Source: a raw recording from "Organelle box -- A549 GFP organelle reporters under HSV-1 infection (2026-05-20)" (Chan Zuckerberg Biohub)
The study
Live A549 human lung adenocarcinoma cells, each well carrying one GFP-tagged organelle marker, were left uninfected or given mCherry-tagged herpes simplex virus 1 (HSV-1) at MOI 3 and imaged on a spinning-disk confocal. The collection pairs organelle reporters with label-free images and virus and DNA signals.

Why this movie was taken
It is one of 16 fields of infected well C2 with the MAP4 marker; 9 fields of uninfected well D2 are the control. Nobody chose it for what it shows, and fields of one well may overlap. Four panels show one field: top left, GFP-MAP4 (microtubules), maximum projection that may not span the cells' whole depth; top right, label-free phase, one plane; bottom left, the virus's mCherry, which fills infected cells, one plane; bottom right, Hoechst (DNA), one plane. There are 8 frames, at 0, 3, 6, 9, 12, 15, 18 and 21 h after virus was added; cells can move, divide or detach unseen between them. 0.349 µm per pixel. Fluorescence has fixed contrast and gamma 0.7, and the brightest parts can saturate. Bleaching, drift and focus are not corrected.

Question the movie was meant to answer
Do the virus signal, microtubules, cell shape and nuclei change over 21 h after virus is added and, if so, when and in which cells?

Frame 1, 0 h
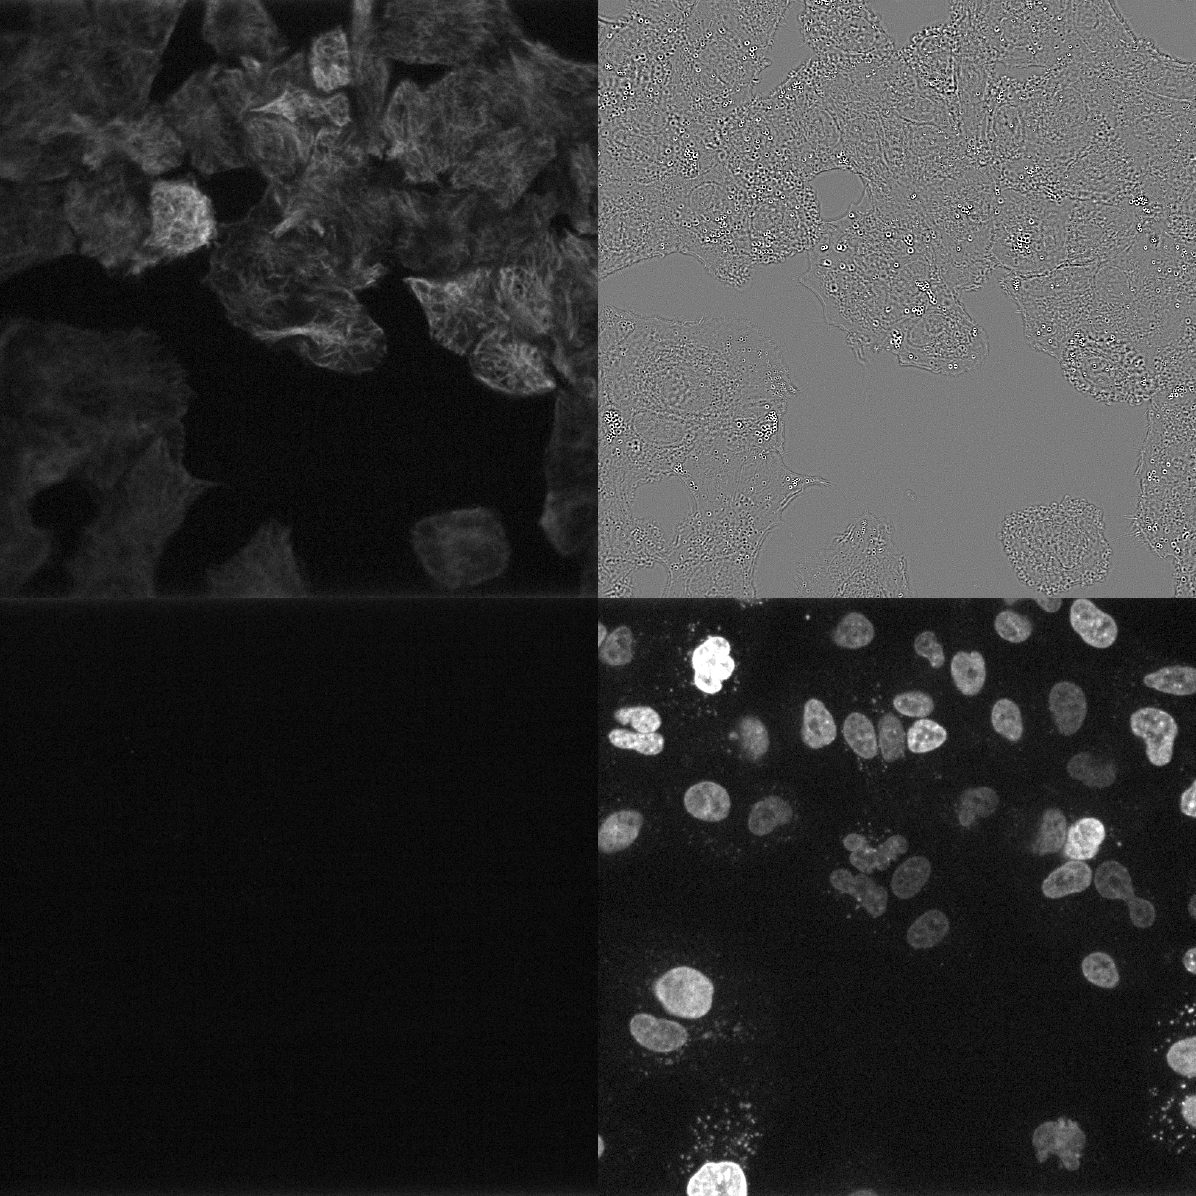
These A549 cells are an epithelial sheet about to meet HSV-1, and at 0 h they show what they look like before the virus has had time to act. MAP4 binds along microtubules and stabilises them, so GFP-MAP4 outlines the tracks that carry vesicles and help shape the cell. From other work, incoming HSV-1 capsids ride these same tracks on dynein to the nucleus, where the viral genome is transcribed and copied; infection later rearranges microtubules, displaces host chromatin and rounds cells up. The mCherry made during infection should show which cells reach viral gene expression, and when.

No cell yet has mCherry above background, as expected before new viral protein is made; this does not tell us which cells have taken up virus. The cells are flat and spread, joined in patches around open ground, with filamentous MAP4 arrays running to their edges. A few cells have much brighter MAP4, probably from uneven reporter expression or greater thickness. Most nuclei are smooth ovals, but some are lobed, fragmented-looking or very large, and Hoechst also marks cytoplasmic specks around several. With no viral signal, these irregularities probably predate infection, perhaps reflecting the line's unstable genome or dye uptake, and should not later be credited to HSV-1.

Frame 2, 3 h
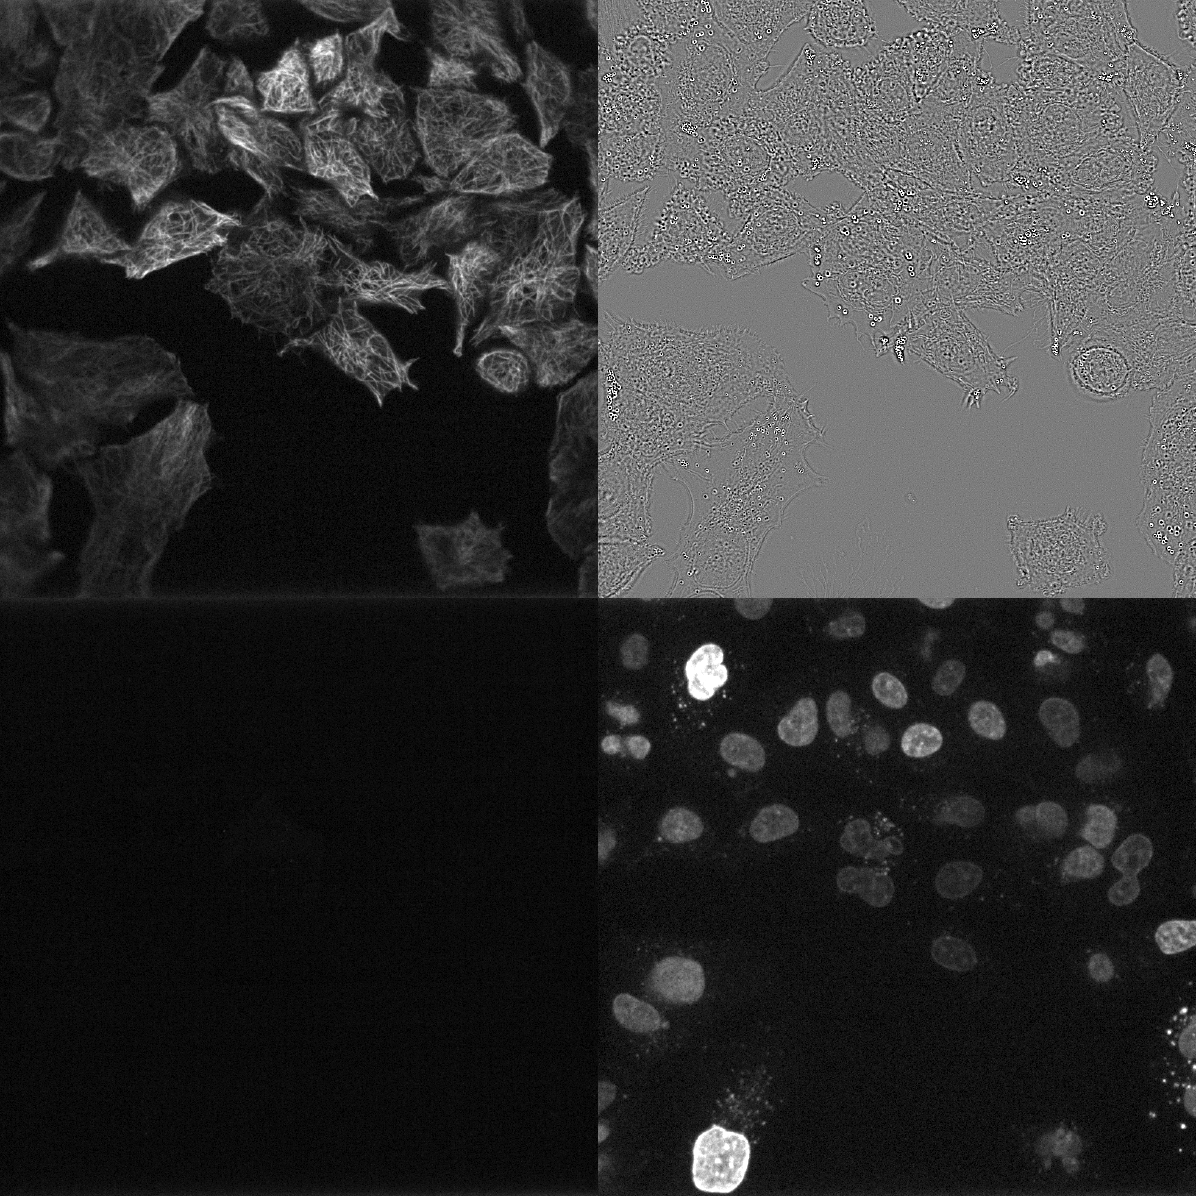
The cells start to draw in and pull apart from one another before most of them make detectable mCherry. A trace above background marks only the broad cell with two lobed nuclei at the patch's lower edge. Gaps open between neighbours, and several margins become angular or spiky, including those of the isolated cell, which suggests retraction around remaining adhesions. The change is still small: MAP4-positive cells cover about 66% of the field, against 69% at 0 h. It could be an early response to viral entry or immediate-early proteins, but uninfected cells also show some angular margins and narrow gaps at this time, so handling or ordinary migration could still explain it.

MAP4 filaments look brighter and sharper in many cells. Better focus is the simplest reason, since uninfected fields swing between haze and sharp filaments in the same way; thicker cells with more compact arrays may contribute. One cell at the sheet's edge has rounded up, with MAP4 forming a basket around its smaller nucleus. No condensed chromosomes or spindle are visible, so mitosis is not supported. Many nuclei stain more weakly; uninfected nuclei also dim early, so bleaching, dye loss or focus could explain this as easily as chromatin change.

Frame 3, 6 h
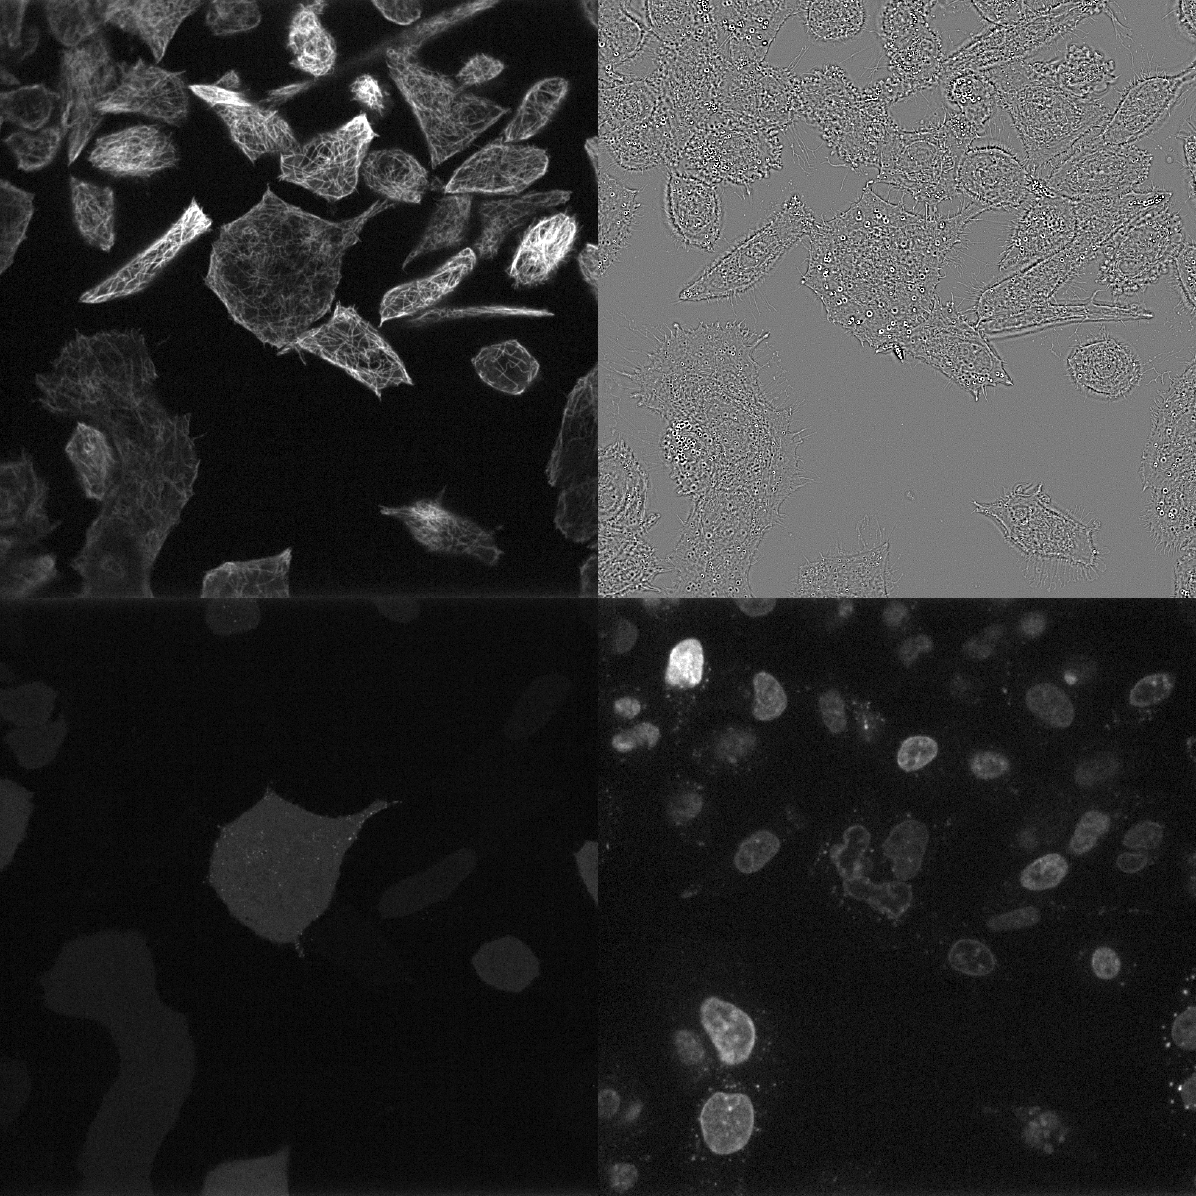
Viral gene expression is now clearly under way, but unevenly, and the sheet breaks up with it. mCherry is strongest in the broad multinucleated cell that hinted at it at 3 h. It also fills the rounded cell at the sheet's edge, the large flat cells across the gap and several others, while many neighbours remain near background. In other cells given an mCherry-expressing HSV-1 at MOI 5, reporter onset also differed by more than 3 h (PMC5671993).

Separate oval, angular and spindle-shaped cells replace the sheet, and their cover falls from about 66% to 55% of the field, while uninfected cells stay joined. This makes an infection effect likely. Cells with little or no mCherry contract too; they may be infected but earlier in expression, or responding to signals from neighbours. MAP4 filaments curve along the tightened margins, and the rounded cell keeps only a sparse, mostly peripheral set, suggesting a remodelled array.

In the broad cell, the lobed nuclei have Hoechst-rich rims and darker interiors, consistent with viral replication compartments displacing chromatin. A third, smoother nucleus now lies within its mCherry area, where the 3 h trace held only two; early fusion is possible, as is overlap. The flat cells likewise share one continuous mCherry area containing two large nuclei.

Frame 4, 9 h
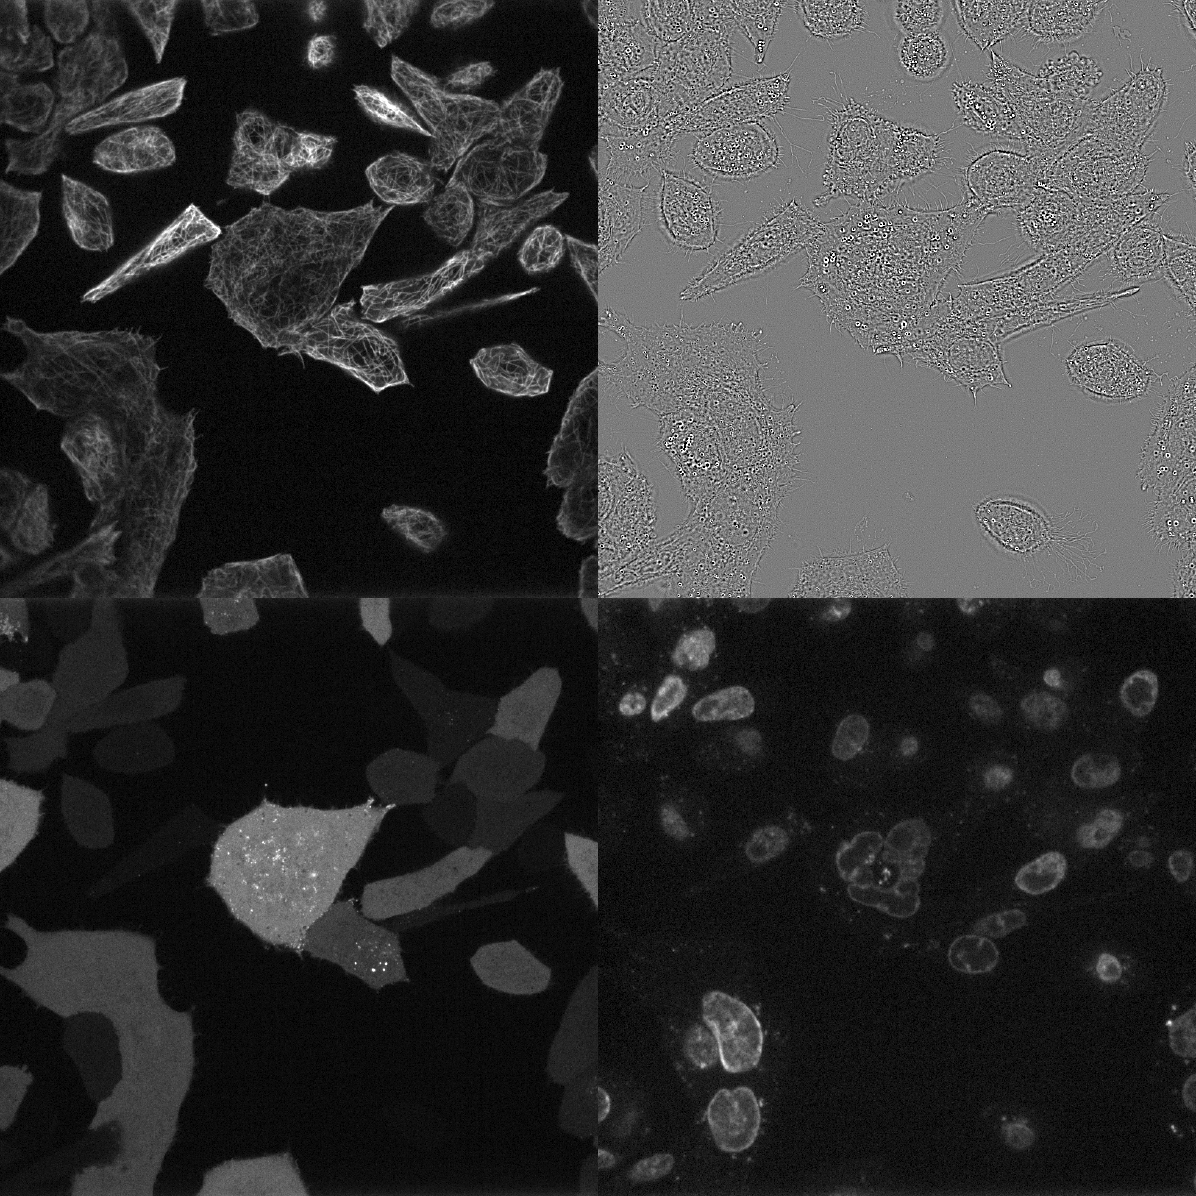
HSV-1 gene expression accelerates and spreads through the population between 6 and 9 h. mCherry climbs steeply in the cells that led at 6 h, and many formerly dark neighbours now fill dimly. Most are probably slow starters from the first inoculum; early cell-to-cell spread is possible. The broad multinucleated cell's mCherry puncta, already faintly present at 6 h, brighten, and its lower neighbour gains bright ones; these could be reporter held in vesicles, aggregates or clustered viral material.

Nuclear remodelling follows: the broad cell's nuclei, its neighbour's, those of the large flat cells and several among the separated cells show clearer Hoechst rims around paler interiors. Uninfected nuclei keep evenly speckled chromatin, which strengthens the case for replication compartments pushing chromatin outward.

Microtubules persist despite this viral load, with MAP4 filaments still crossing the broad cell. The rounded cell at the sheet's edge gains mCherry yet becomes more angular and refills with filaments, so its rounding was not terminal. Conversely, the isolated cell shrinks to an oval trailing retraction fibres with at most a trace of mCherry, again separating contraction from reporter level.

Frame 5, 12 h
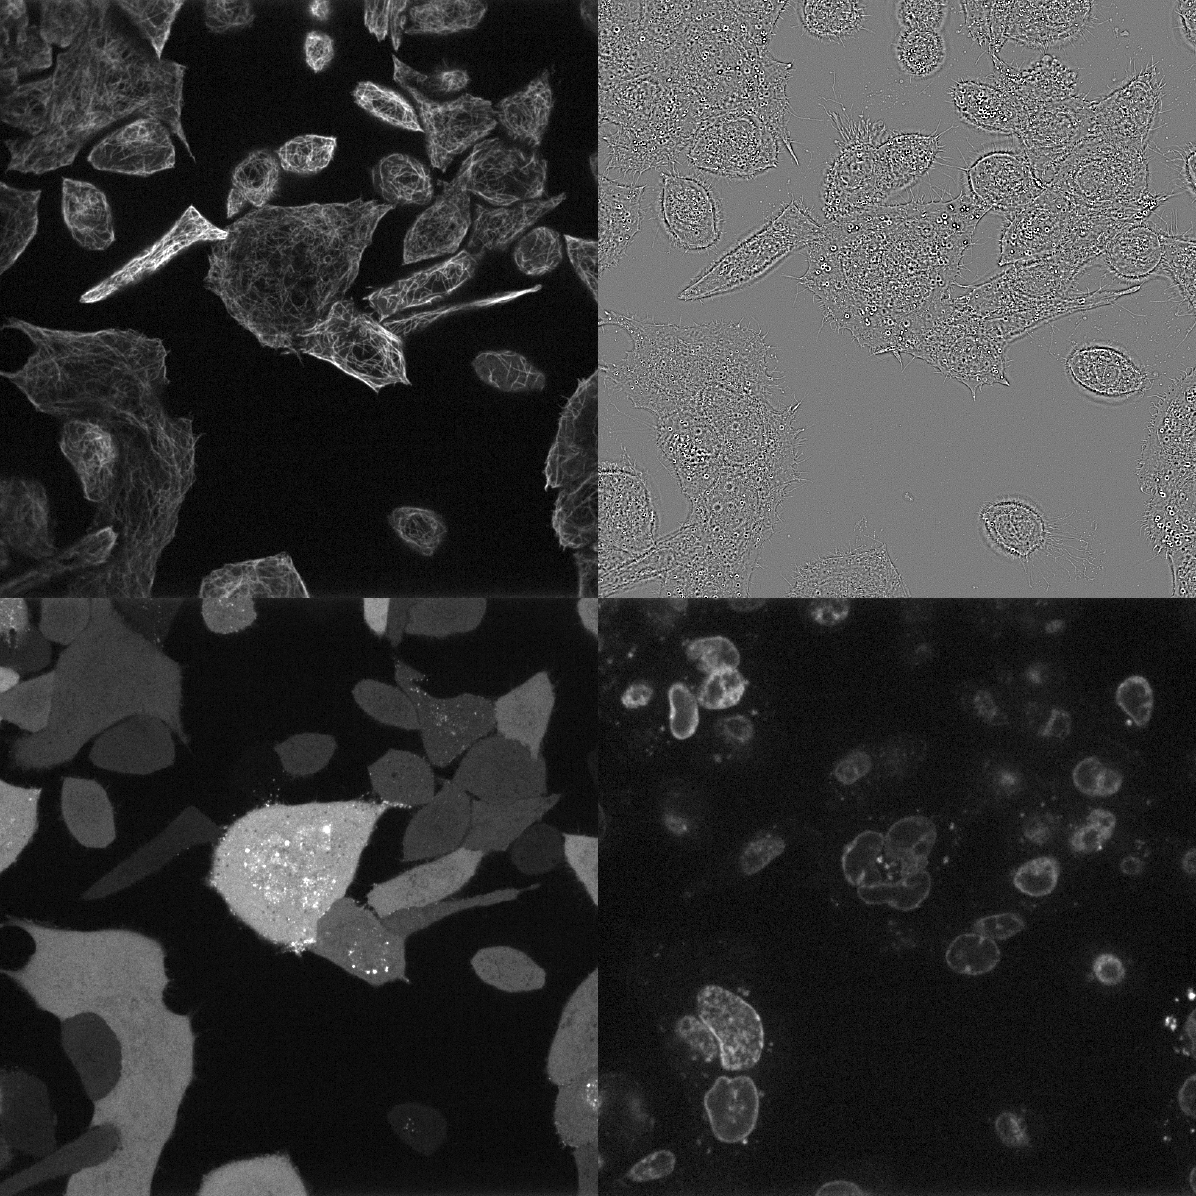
Infection now moves into its later stage across most of the field, and a group of cells has probably fused. Near the upper sheet edge, a spindle-shaped cell that carried clearly less mCherry than its neighbour at 9 h loses its separate outline. One broad mCherry-filled area with a continuous MAP4 network takes its place, its reporter level is nearly even, and three nuclei crowd together inside it. Mixing of cytoplasm after viral fusion glycoproteins reach the cell surface would explain this; one cell spreading over another is less likely but not excluded.

mCherry keeps rising in early and late starters alike. The isolated contracted cell is now clearly positive and holds a few puncta, so at least some of its contraction came before detectable reporter. The broad multinucleated cell's larger puncta begin to cluster over its nuclei, and others sit at its margins; these could be viral material, vesicles or aggregates.

More nuclei show Hoechst-rich rims, including those of the fusing group and the rounded cell. In the upper large flat cell's nucleus, chromatin breaks into fine clumps, while the adjoining nucleus keeps mainly a rim. The rounded cell's MAP4 array dims and thins again, so its recovery did not last, yet the broad cell keeps a dense network.

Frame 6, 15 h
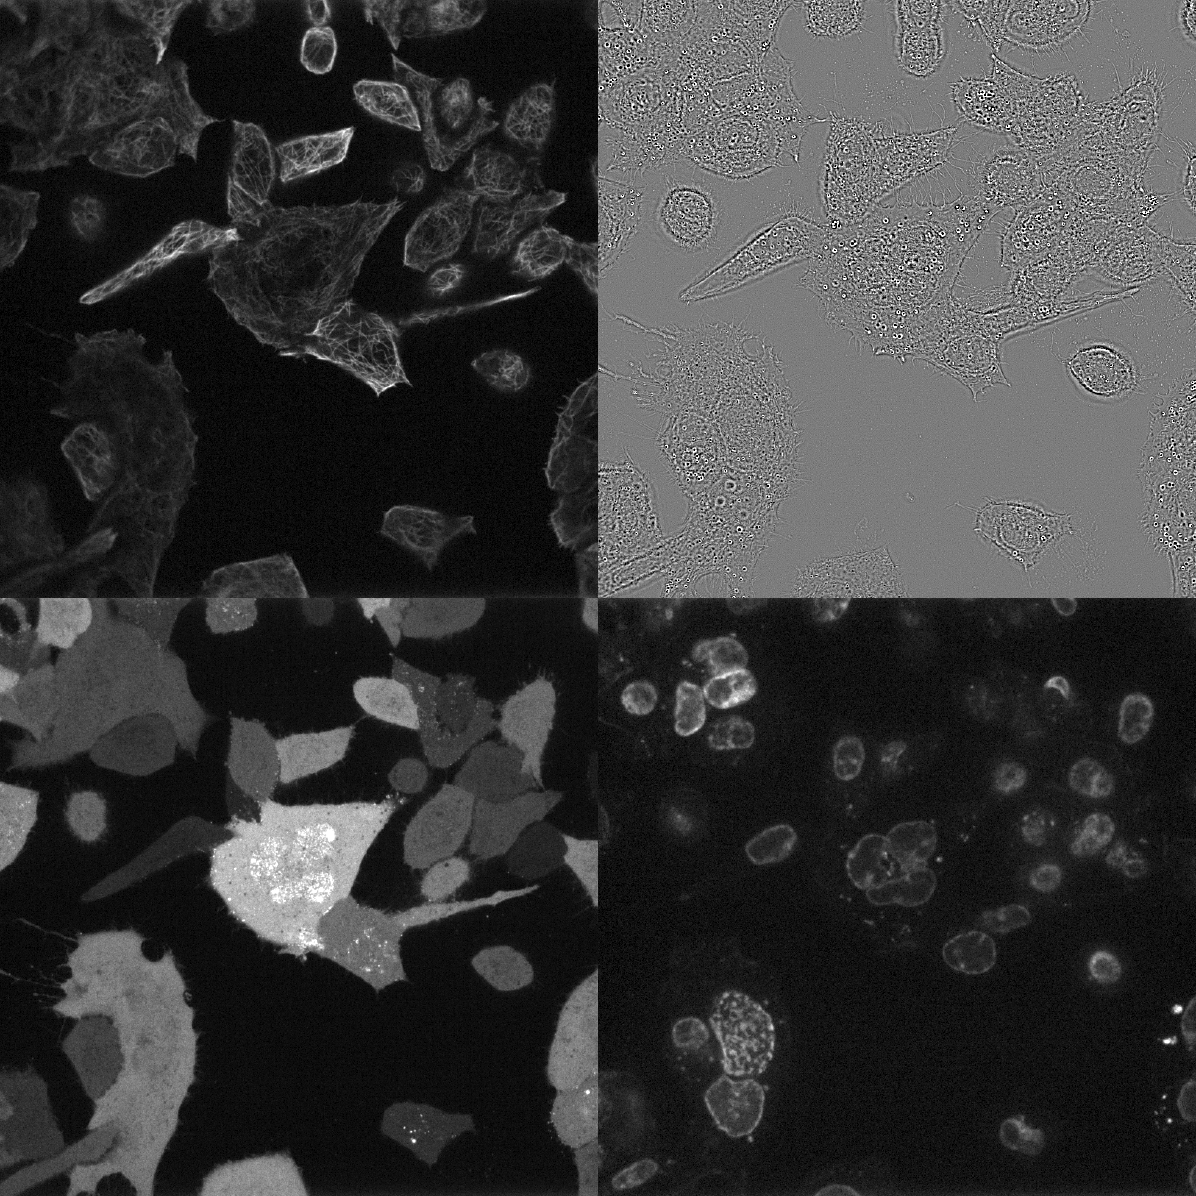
Viral product now builds up at the nuclei of the leading cell while MAP4 signal falls across much of the field. In the broad multinucleated cell, fine mCherry granules gather into patches that match its three nuclei, suggesting nuclear accumulation or assembly of tagged viral material, though perinuclear aggregates are possible.

The large flat cells retract, leaving thin fibres behind, and their MAP4 filaments fade into haze. The clumped chromatin in one of their nuclei coarsens into distinct islands, probably broken up around replication compartments. MAP4 drops by roughly a third overall, in strongly and weakly mCherry-positive cells alike, while a few, such as the broad cell's lower neighbour, barely change. The fall does not follow viral load, and an uninfected field dims similarly at this time, so focus or bleaching may explain much of it; filaments can still be traced in the broad cell.

Other cells lag: two above the broad cell gain mCherry sharply, while the lower isolated cell spreads again and regains filaments, so its contraction was reversible. Sharp mCherry steps between touching cells show that many have not mixed cytoplasm, arguing against widespread fusion.

